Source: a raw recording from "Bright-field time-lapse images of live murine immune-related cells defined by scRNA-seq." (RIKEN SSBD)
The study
Single live mouse cells were filmed in bright field, then isolated by an automated cell picker and profiled by single-cell RNA sequencing, which gave each cell its type. One set covers three cell lines (T cell, leukemia, hematopoietic progenitor), apparently imaged as a mixture (inferred from the file name); another covers primary blood CD4+ T, CD8+ T and B cells.

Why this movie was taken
It is one of many single-cell recordings in a collection pairing live images with sequencing-defined types; it was not chosen for any event. This cell was typed as the T cell line. No treatment, stimulus or control is recorded; medium, temperature and substrate are unknown. Nikon Ti2-E, 20x objective, one focal plane, no marker: grey levels are optical contrast and depend on focus. There are 30 frames, 1 min apart, 0 to 29 min, none dropped or averaged. The field is 32 x 32 µm, enlarged 4x from 100 x 100 pixels (0.08 µm per pixel as shown), so fine detail is limited. The crop appears re-centred on the cell in each frame (inferred), so travel across the dish cannot be read.

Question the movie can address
What do the cell's outline, surface and internal texture look like, and do they change over 29 min?

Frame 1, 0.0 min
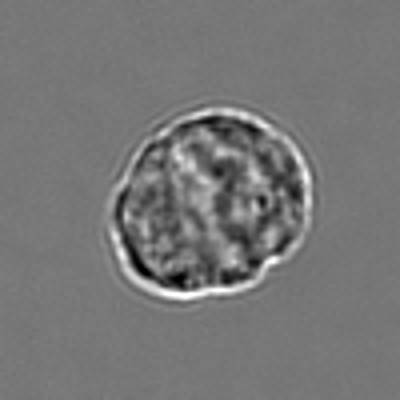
This is a single mouse T-line lymphocyte, later typed by its own transcriptome. In such cells an actomyosin cortex under the plasma membrane holds tension against internal pressure and sets the outline, while a large nucleus usually fills most of the volume and leaves a thin cytoplasm for mitochondria, vesicles and the centrosome. Lymphocytes without firm adhesion or a polarizing cue generally stay rounded; local changes in cortical tension or membrane attachment produce blebs, ruffles or a leading edge. With no recorded stimulus, the movie asks how far this cell remodels its surface and interior by itself in half an hour.

At the start the cell is rounded but not smooth. It is about 15–16 µm across, well above the 6–7 µm or so of a resting primary mouse T cell, which fits a growing line. Its continuous, sharp border suggests an intact membrane. Shallow lobes meet at a distinct notch on one flank, with a weaker indentation nearby, so cortical tension or membrane attachment is probably uneven there; whether these are active blebs needs later frames. No uropod or lamellipodium is evident. The interior is coarsely mottled, with a few compact dark spots that could be vesicles, granules or nucleolar material, and I cannot trace a nuclear boundary in this focal plane.

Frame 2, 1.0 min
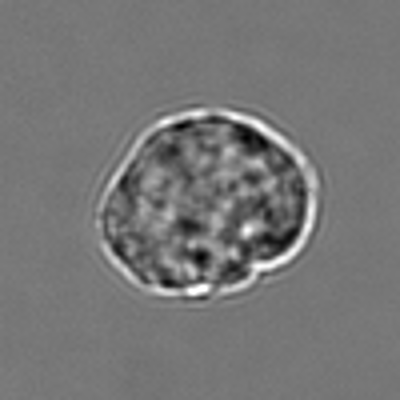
The cell is actively reshaping its surface: within a minute it has widened from about 16 to 17.5 µm along one axis while the other stays near 15 µm. Its flanks are straighter and meet in a blunt corner on the side away from the notch, where the earlier shallow dents have smoothed out. Local imbalances between cortical contraction and internal pressure could do this by pushing cytoplasm toward softer regions, without any change in volume; a slight roll or tilt of an irregular cell could also contribute.

The main notch persists and looks sharper, with a fuller lobe beside it. This favours a real fold between two cortical domains, but not yet a bleb, since no cycle of expansion and retraction has been seen. Few internal spots can be matched to the earlier ones. Organelles have probably shifted as the cell deformed, though a small focus change or roll would also replace much of this texture. No sustained leading edge or uropod is evident.

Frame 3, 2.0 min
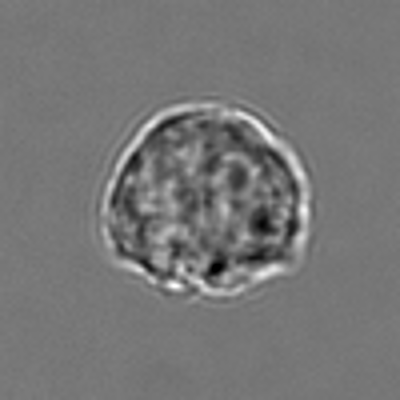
The cell has pulled back from last minute's elongation, its long axis shortening from about 17.5 to 16 µm, while surface activity stays concentrated on the side that held the notch. The opposite side forms a broad, nearly smooth dome. The notched side is flattened and crumpled: the full lobe beside the notch has lost its rounded contour, and a small bulge now sits between a tight crease and a shallow concavity. Uneven cortical contraction, with membrane folding where tension is low, could produce this within a minute; rolling of a lobed cell could also contribute.

The notch is therefore less stable than I suggested, since the sharp fold has not kept its shape or place. The new bulge could be an early bleb, but one frame cannot show whether it is growing. Inside, a ring about 3 µm across with a darker centre has come into view, possibly a nucleolus or vacuole brought into focus. Polarity toward migration is still not evident.

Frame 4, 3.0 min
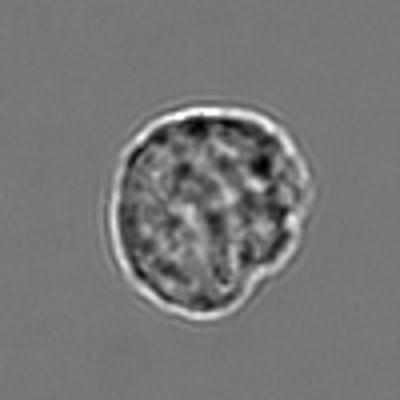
The whole cell has probably turned by roughly 50° in the viewing plane, carrying its creased flank with it. The two indentations and the low lobe between them now lie on an adjacent side in much the same order, and the large dark internal body beside that flank appears to have shifted through a similar angle. A loosely attached lymphocyte could roll in moving medium or be turned by its own changing contacts; these frames cannot separate the two.

Rotation does not explain everything. The cell has rounded up, losing the sharp shoulders on either side of the flattened flank, while the crease has opened into a shallower concavity. The cortex there has probably relaxed or been pushed out by internal pressure. Beside the other indentation, a faint, thin-edged pocket of membrane could be a small bleb or ruffle.

My earlier reading that the notch had changed place may partly reflect turning. The 3 µm ring can no longer be identified, so its nature remains open.

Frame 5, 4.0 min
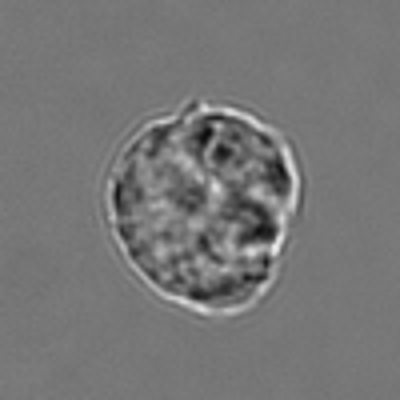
The cell keeps remodelling locally, with a small, thin-edged projection about 1–1.5 µm across now standing out where the neighbouring border was smooth. The border beside it steps inward and seems to overlap, so a short membrane fold or ruffle is at least as likely as a pressure-driven bleb. A bleb would form where membrane lifts off the cortex, then round up or retract over the next minute or so.

Elsewhere, the deep indentation beside the low lobe has given way to a shallow, nearly flat stretch, and the thin pocket of the last frame is no longer evident. If the large dark body near the border is the same one as before, its shift suggests a further turn of roughly 30–40°. That could carry the indentation round but would not by itself flatten it, so cortical relaxation or out-of-plane tilt probably contributes.

Cell size is nearly unchanged. The interior is again largely rearranged, although a slight focus shift may contribute. No leading edge or uropod has formed.

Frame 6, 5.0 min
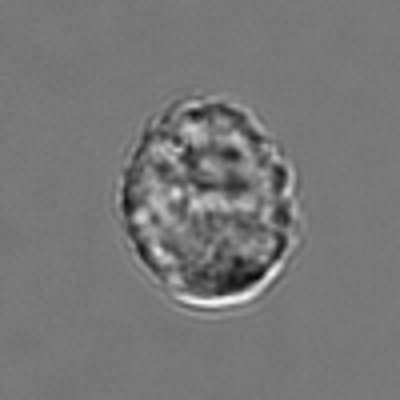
The cell has narrowed into an oval, and its surface is now rougher. Its short axis drops from about 15 to 14 µm while the long axis stays near 16.5 µm. Cortical contraction around the flanks could produce this, but so could a roll that presents a narrower profile. The roll probably contributes: the crisp rim survives only around one smooth pole and the interior has again been replaced, as expected if much of the border moved out of focus.

Along the flank that had flattened, the membrane now bulges in two or three small lobes, each 1.5–2 µm, separated by tight creases. These could be small blebs where membrane has lifted off the cortex, or folds of slack membrane as the cell narrows. The short projection is gone as a separate feature, and a broad, low cap with a stepped shoulder occupies that end. Absorption into the cap or rotation out of view are both possible. The cap is not evidently a lamellipodium, so the oval shape alone does not show migratory polarity.

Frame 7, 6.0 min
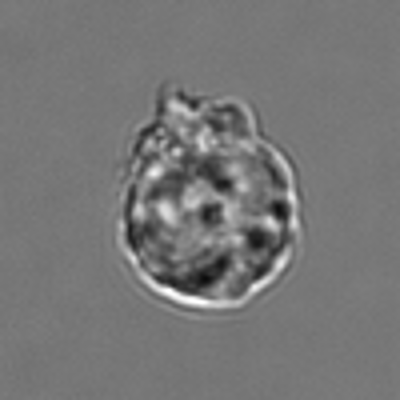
The cell has concentrated its protrusive activity at one pole, giving its clearest asymmetry so far. From the end that carried the low cap, a rounded, thin-rimmed lobe about 3–4 µm wide now stands out, with a narrow, irregular projection beside it, while the rest of the cell has rounded into a body about 14 µm across. Pressure from the contracting cortex could have pushed cytoplasm out where the cortex was weak, making the smooth lobe a good bleb candidate. The pointed neighbour looks more like an actin-supported ruffle or a membrane fold.

The stepped cap already lay at this end and the opposite pole stays smooth, so local outgrowth fits better than in-plane turning, though out-of-plane tilt could exaggerate it. The small flank lobes are gone, through retraction or tilting out of view. Fine granules crowd beneath the protrusions, perhaps organelle-rich cytoplasm. Whether this pole becomes a leading edge, a uropod or neither depends on whether it persists.

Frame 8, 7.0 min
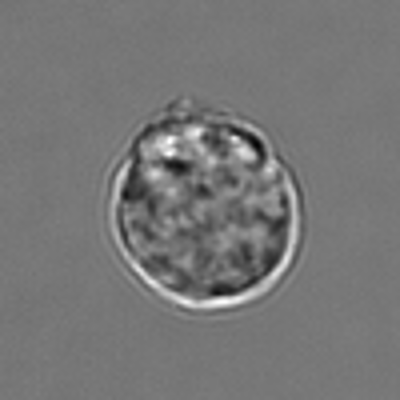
The cell has drawn its protrusions back into a broad, low cap, while the pole they came from remains distinct. The rounded lobe, which appeared and sank within about two minutes, no longer stands clear, and the irregular projection is reduced to a tag about 1 µm high. Such a short life fits a bleb whose membrane regained a contractile cortex and was pulled in: blebs elsewhere expand in 10–30 s and retract over 1–2 min [PMC4632591], so frames a minute apart would catch only parts of a cycle. The tag and the cap's shoulder both sit about 25–30° further round the body, and some interior texture follows, so the cell probably turned a little too; a turn in the plane would carry the lobe round without sinking it, but tilting of this pole out of the viewing plane could foreshorten it.

The cap is now about 10–11 µm wide, with a step at each shoulder, and the body has widened from about 14 to 15 µm, as if displaced cytoplasm had returned. High-contrast material still crowds under the cap, while the rest is more finely mottled, partly perhaps through a focus change. A cap at this end in three successive frames suggests persistent surface asymmetry, but not a leading edge or uropod.

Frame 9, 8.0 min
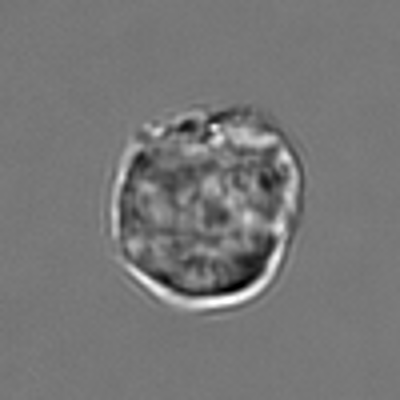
The cell keeps its rough surface on one side, but that surface has lost the single-cap arrangement. The low cap has given way to a ragged, creased margin, with a small beaded tag at one shoulder, a dark cleft near the middle and a thin-edged lobe beyond it. The lobe continues into a shallow bulge along the adjacent flank, ending in a step near the smooth pole. Cortical contraction after the protrusions withdrew could leave slack membrane folded like this, while the flank bulge may mark weaker membrane–cortex attachment.

A partial turn is a serious alternative: the cleft and flank step lie about as far apart as the cap's two shoulders did, as if the cap had swung roughly 60° round the cell. The irregular projection does not reappear in the corresponding place, though, and the beaded tag lies on the other side, so turning alone is insufficient.

The cell's size barely changes, at about 15 by 16 µm. Its opposite pole remains smooth and rounded, so surface asymmetry persists, but without a leading edge or uropod.

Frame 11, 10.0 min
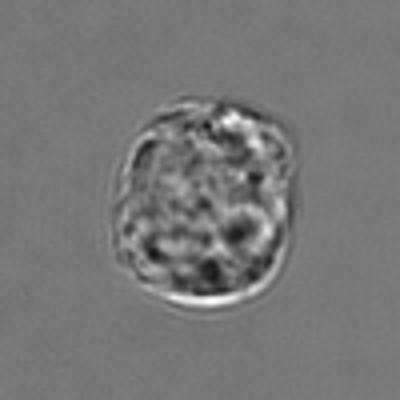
The cell first inflated its ragged end, then began to roughen a flank that had been smooth. By 9 min the creased margin had filled into a broad, thin-rimmed dome about 8–9 µm wide, and the cell had become longer and narrower, near 17 by 14.5 µm. Cortical squeezing of the flanks could have pushed cytoplasm into this weaker end and unfolded slack membrane there. The interior kept much of its pattern, with no measurable turn, so local inflation fits better here than a roll or tilt of the whole cell.

By 10 min that internal pattern is lost and the dome is uneven again, with folds and a small lobe at one shoulder, so its smooth phase was brief. A low lobe with a faint double border now lies along the opposite flank near the smooth pole, leaving a shorter crisp rim. Membrane activity is therefore less confined to one end than I suggested, unless rolling has brought rough surface into view.

A dark body with a pale halo, about 4 µm across, now stands out near the smooth pole. It could be a vacuole or nucleolus, but the coarser texture and thinner rim suggest a focus or depth change, so it need not be new.

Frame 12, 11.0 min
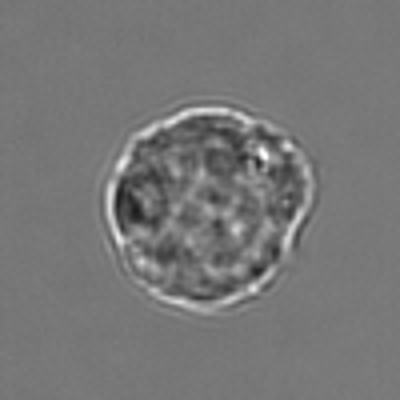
The cell has rounded up over most of its border and now has one broad lobe, at the shoulder of the formerly ragged end where a small lobe sat a minute ago. This lobe is about 8–9 µm wide and stands roughly 2 µm proud, with a kink on one side and a shallow concavity on the other. Cortical tension elsewhere may have driven cytoplasm into this weaker stretch. Granular material fills the lobe, whereas fresh blebs in other cells usually start clear, so it may be an older bleb or a bulge of the cell body. A partial roll could also have brought it into profile.

Along the opposite flank, the doubled border has mostly merged into a single rim. Slack membrane may have been taken up there, but the rim is crisper almost all round, so a focus change probably exaggerates the smoothing. The haloed body is gone from its place; the dark patch now beside the far flank cannot be matched to it. No leading edge is evident.

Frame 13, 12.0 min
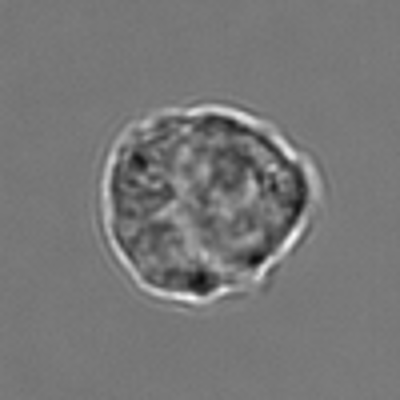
The cell has turned slightly and, at the same time, flattened its large lobe. Interior texture fits a turn of about 15°, and a granule cluster beside the lobe and a dark body near the border shift by about 20–30° in the same direction. Such a turn could arise from loose attachment or local contacts. The concavity beside the lobe appears to have moved further, roughly 40°, so the border was probably remodelled as well as carried round.

The lobe also changes shape: its rounded, 2 µm bulge is now a blunt wedge with nearly straight sides and a low, thick-rimmed cap about 5 µm wide. Cortical contraction could have pulled it back into the body, although out-of-plane tilt would also flatten it. Granules still lie beneath the cap, which supports a bulge of cell body over a fresh bleb.

Beyond the wedge, a shallow dent interrupts the border; it may be the earlier concavity, carried round and sharpened. A faint, doubled border has appeared on the opposite shoulder, perhaps slack membrane or a low fold. The cell is now about 17 by 16 µm, still without a lamellipodium or uropod.

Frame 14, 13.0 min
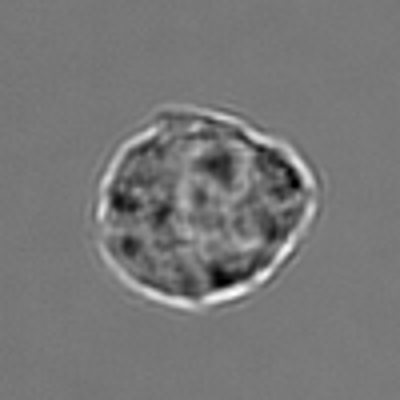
The cell's interior has probably turned back by about 25°, opposite to last minute's turn, while its border is remodelled without clearly following. Dark bodies near two sides shift by about 15–30° in one sense, as the central texture does, yet the corner at the wedge stays nearly in place. The cortex may therefore have reshaped as the cell body turned beneath it, though tilt could also uncouple the two.

Along the border, next to the stretch that looked doubled a minute ago, a low, thin-rimmed cap has risen, about 7 µm wide and 1–1.5 µm high, with a sharp step at one end. The space beneath it is paler and less granular than the body, so membrane lifting off the cortex, as in a broad early bleb, is plausible; a fold of slack membrane seen edge-on could look the same. It need not have grown from the doubled stretch, since a turn would have carried that the other way. Meanwhile the dent beyond the wedge has filled into a smooth rim, perhaps as tension evened out there, and the wedge is now a corner without its blunt cap.

A dark patch of 2–3 µm near the cell's middle has sharpened. It could be a nucleolus, but darker spots elsewhere suggest a focus change too. Overall size is nearly unchanged, so cytoplasm is probably being redistributed.

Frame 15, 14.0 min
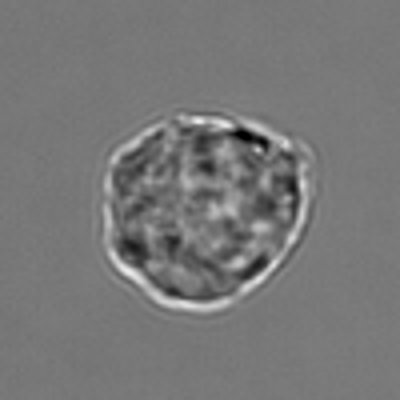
The cell has probably turned again, by about 25–30°, while drawing its border in. Several dark bodies near the border on opposite sides, and some of the smaller interior marks, shift by similar angles in the same direction, which bulk turning explains better than separate organelle movements. Fluid motion or changing local contacts could drive it.

On that reading, the broad cap has been carried round and reduced to an almost straight stretch about 6 µm long, ending in a small step. A cortex re-formed under lifted membrane could pull it flat like this within a minute, making the cap a fair candidate for a short-lived bleb; tilt or an unfolding crease remains possible. The blunt wedge is also lost, and a faint, thin-edged tag about 1 µm across sits near where its tip would now lie, perhaps slack membrane left by retraction. A shallow dent has appeared on the far flank.

The profile is slightly smaller, about 16.5 by 15.5 µm, but a single plane cannot show volume loss. No leading edge or uropod has formed.

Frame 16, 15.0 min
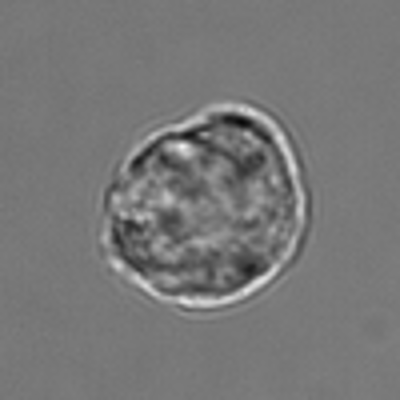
The cell has gathered one flank into a broad lobe, about 9–10 µm across its base, bounded on one side by a new shallow concavity. The lobe's crest stands only about 1 µm beyond the earlier border. Much of its prominence comes from the neighbouring shoulders drawing in, so local cortical contraction there, with cytoplasm shifted into the lobe, fits better than simple outgrowth.

A dark curved line runs inward from the concavity beneath the lobe, as if continuing the body's contour. It could be an old cortex left under lifted membrane, as in blebs of other cells, or a surface fold or nuclear edge. The granules already filling the lobe make a fresh, clear bleb less likely.

The small tag is gone, and the far flank now has a faint, doubled border, possibly slack membrane or a rim tilted out of focus. The central texture fits a further turn of about 35° in the same sense as the last, but a dark patch near the border opposite the concavity stays nearly in place. Either the core turned more than the periphery, or that patch is not the same body, so how far the whole cell turned is unsettled.

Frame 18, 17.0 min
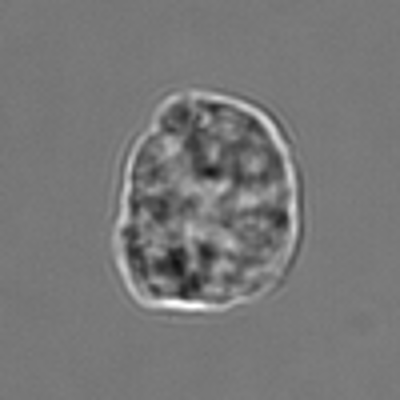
The cell first drew its broad lobe into a corner, then turned, lengthened and roughened over more of its surface. By 16 min the concavity beside the lobe had straightened and the crest had narrowed to a blunt point, with the opposite side a smooth arc. The rest of the outline stayed nearly in register, so cortical contraction along both flanks, squeezing the bulge, fits better than a turn in the plane, although tilt could sharpen the profile too. No separate bleb was left behind, which supports a reshaped bulge of cell body.

By 17 min the cell measures about 17.5 by 14.5 µm and has probably turned by about 30°, which would bring the blunt point round to this end of the long axis. In its place is a small lobe, 3–4 µm wide, set off by a pale line running inward; it could be a bleb or a membrane fold. The opposite end is now flattened and stepped, with coarse dark material nearby. Some of this may be a haloed dark body from near the border, carried round by the turn, beside newly crowded organelles; focus change may exaggerate the coarseness. Elongation alone does not establish migratory polarity.

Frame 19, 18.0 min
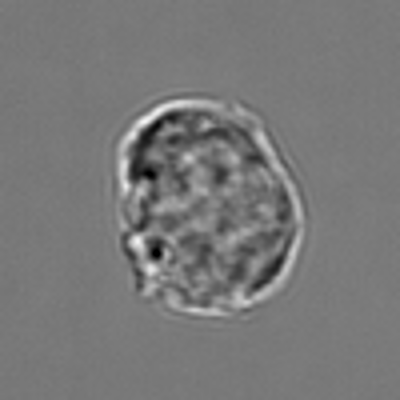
The cell has exchanged smooth and rough surface: the flattened, stepped end has rounded out, while about 5 µm of the neighbouring flank has become ragged and beaded. Slack membrane folding over a locally contracted cortex could produce this. The flank's border also turns dark and broken, so part of it probably lies at a different height, and a roll likely brought some of these folds into view. The overall profile stays near 17 by 15 µm, giving no sign of collapse, though a small membrane defect cannot be excluded.

Just inside the ragged flank is a very dark spot about 1.2 µm across with a pale halo, perhaps a vesicle, lipid droplet or small bleb seen end-on. It cannot be matched to the earlier coarse dark material.

The small lobe at the other end is gone, leaving a smooth arc, and a thin tag now interrupts the opposite shoulder. Smooth dark crescents lie beneath the rim there and on the far side, possibly organelle-poor cytoplasm around the finely mottled centre, although focus could contribute. No leading edge is evident.

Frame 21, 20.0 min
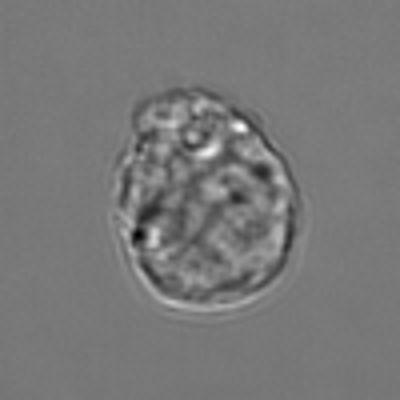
The cell first smoothed its ragged flank, then roughened the neighbouring pole. By 19 min a continuous rim had replaced the beaded border, so slack membrane was probably taken up or rolled away, and the membrane defect I could not exclude looks unlikely. The pole meanwhile became an angular corner, with a shallow dent on one shoulder. Beyond the flank away from that pole, faint parallel bands reach 2.5–3 µm past the rim at 19 min and largely vanish at 20 min. They are broader than the cell's ordinary rim fringe and could be a thin veil or the edge of something out of focus.

By 20 min the pole carries a crumpled cap about 8–9 µm wide, ending in a thin-edged lobe of 4–5 µm beside a notch. Cortical contraction could have pushed cytoplasm into this weaker region; the lobe may be a bleb or a fold. A ring about 2 µm across beneath the pole and a dark body beside a small flank tag both stay nearly in place, favouring local remodelling over a large in-plane turn. The ring may be a vesicle or vacuole. The rim's reversed contrast along the cap signals a change of focus or tilt, which could exaggerate the roughness.

The profile remains near 17.5 by 14.5 µm, and the opposite pole is smooth.

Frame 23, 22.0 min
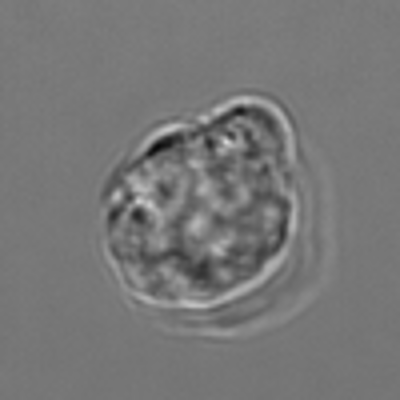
The cell swells its active pole into a lobe, while the edge of what is probably a second, defocused cell emerges from behind its smooth flank. At 21 min that pole was still a narrow cap above a scalloped flank. By 22 min the cap, the notch, the flank bulge next to it and a bright granule cluster beneath appear roughly 40° further round. The rest of the interior shows no matching turn, so bulk turning is possible but local remodelling of the border, or a roll, is as likely. The lobe is now smoother, about 8 µm wide and 2.5 µm proud, which suggests that cytoplasm pushed into it and unfolded slack membrane; granules near its base fit a bulge of cell body better than a fresh bleb.

Beyond the smooth flank, a faint crescent reaches 3–4 µm past the border at 21 min and is clearer at 22 min, where faint bands were already present at 19 min. Its outer edge is a smooth arc with the curvature of a whole cell, it is made of several parallel bands like the fringes of a defocused border, and the space inside it is faintly textured. These features favour a neighbour at another height over a lamellipodium-like veil or a large clear bleb, though the last two cannot yet be excluded.

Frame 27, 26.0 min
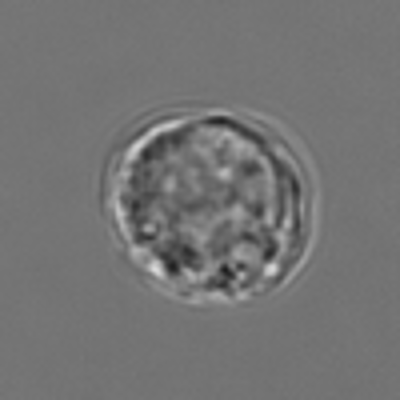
Two cells now overlap, and the crescent beyond the smooth flank proves to be the edge of a neighbour at another height. At 23 min the crescent thickens and shows granular texture, while the first cell's lobe subsides and its notch largely fills; the first cell's interior stays in register, so this is a local change of its surface. At 24 min two complete, granular outlines, each about 15–16 µm across, lie with centres roughly 6 µm apart, the original probably being the one on its former side. A protrusion would hardly contain a second cell-sized body, and the subsequent loss of the double outline argues against division. Drift, rolling or motility could each have shifted the pair. The outer edge of the probable original has turned from bright to dark, whereas the neighbour's is bright, so the two lie on different sides of best focus.

By 25 min the outlines nearly coincide: one round body, about 16 µm across, carries a thin dark-edged crescent on one flank, and at 26 min the border is double on both sides. The cells are therefore probably stacked almost exactly. The sharper, bright-edged body could be the neighbour brought into focus or the original refocused, so its rounding and the coarse dark material along one margin cannot safely be read as changes in the original cell.

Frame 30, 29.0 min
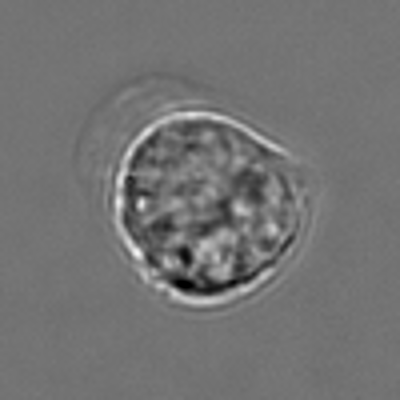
The two cells have separated again, with the defocused one now on the opposite side of the sharper one. At 27 min a pale cap about 14 µm wide reaches 4 µm beyond the focused body. It resembles a lamellipodium-like front, but its outer edge follows a circle about 15 µm across, the size of a whole cell, and the space inside is textured rather than clear. Between 27 and 28 min it swings roughly 25–40° round the body without a matching turn of the crumpled pole, then fades as an object leaving focus would. A second cell passing above or below fits all of this better than a veil or bleb.

Which cell is which is unsettled. The cap has the dark outer edge that the original cell had at 24 min, and lies on the side the original then occupied, while the focused body has the neighbour's bright edge. The focused cell may therefore be the neighbour, unless both changed height as they crossed.

The focused body itself remodels: at 27 min it tapers to a crumpled, granule-rich pole, and by 29 min a continuous rim has replaced it, probably as slack membrane was taken up or rolled away, while a nearby flank has straightened into a blunt corner. The half hour therefore shows repeated surface remodelling, but no proven migration or leading edge.

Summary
A lymphocyte's outline reflects the balance between a contractile actomyosin cortex and internal pressure. Where the cortex weakens or detaches, membrane can bulge; where it contracts, slack membrane folds. This T-line cell kept a continuous border but changed its surface within single minutes. It began rounded and notched (0 min), narrowed to about 16.5 by 14 µm with small flank lobes (5 min), then pushed out a lobe at one pole (6 min) that sank by 7 min. Its ragged end inflated at 9 min while the interior stayed in place. A broad granule-filled lobe formed at 11 min and flattened by 12 min. A paler, thin-rimmed cap rose at 13 min and was probably drawn flat at 14 min. The cell lengthened to about 17.5 by 14.5 µm (17 min), with a crumpled cap at 20 min. It also appeared to turn several times. A second, defocused cell then crossed it: its edge showed faintly at 19 min and clearly from 21 min, two granular outlines overlapped at 24 min, they were nearly stacked at 25–26 min, and one stood out on the opposite side at 27–29 min. From 24 min it is uncertain which cell is the original.

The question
The movie answers partly. The outline and surface are clear up to about 23 min: a rounded to oval body, roughly 14–17.5 µm across, with notches, lobes, folds and smooth arcs that change from minute to minute (0, 5, 11 and 17 min; lobe rise and fall at 6–7 and 13–14 min). No uropod or proven lamellipodium formed; the pale cap at 27 min that looks like a leading edge is most probably the other cell. The interior stayed mottled and granular, but its changes are poorly answered. Some turns could be followed through it, yet in many steps turning, tilt and focus replaced the visible texture, and no nuclear boundary could be followed. The overlap makes a start-to-end comparison unsafe, and re-centring hides migration.

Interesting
1. Lobes rose and fell within one to two minutes (6–7 and 13–14 min). These may be bleb cycles in which a new cortex retracts detached membrane. Blebs elsewhere expand in 10–30 s and retract over 1–2 min [PMC4632591], so frames a minute apart undersample them. Another T-line cell in this collection also raised a single lobe that was gone a minute later. Confidence is moderate for real reshaping, low for blebbing. Imaging F-actin and membrane every few seconds, with and without blebbistatin, would test whether membrane lifts off before actin returns and whether retraction needs myosin.

2. Two cells crossed, and the focused one at the end may not be the one filmed at the start. The cap at 27–29 min is cell-sized and textured, has the dark edge of the probable original at 24 min, and lies on that cell's side. Confidence is high that two cells overlap at 24 min, fairly high that the later cap is one of them, and low to moderate that the two exchanged roles. This matters for matching images to picked transcriptomes. Uncropped z-stacks with a nuclear label would settle it.

3. The cell seemed to turn by about 60° at 3 min and 15° at 12 min, then by about 25–35° in most minutes from 13 to 17 min, apparently always in the same sense, perhaps through weak adhesion or flow. The two other T-line cells tested turned by about 12° or less per minute in their last minutes. Confidence in turning is moderate, in its cause low. Tracking a nuclear label in 3D on adhesive and passivated surfaces, with beads reporting flow, would separate contacts from fluid motion.

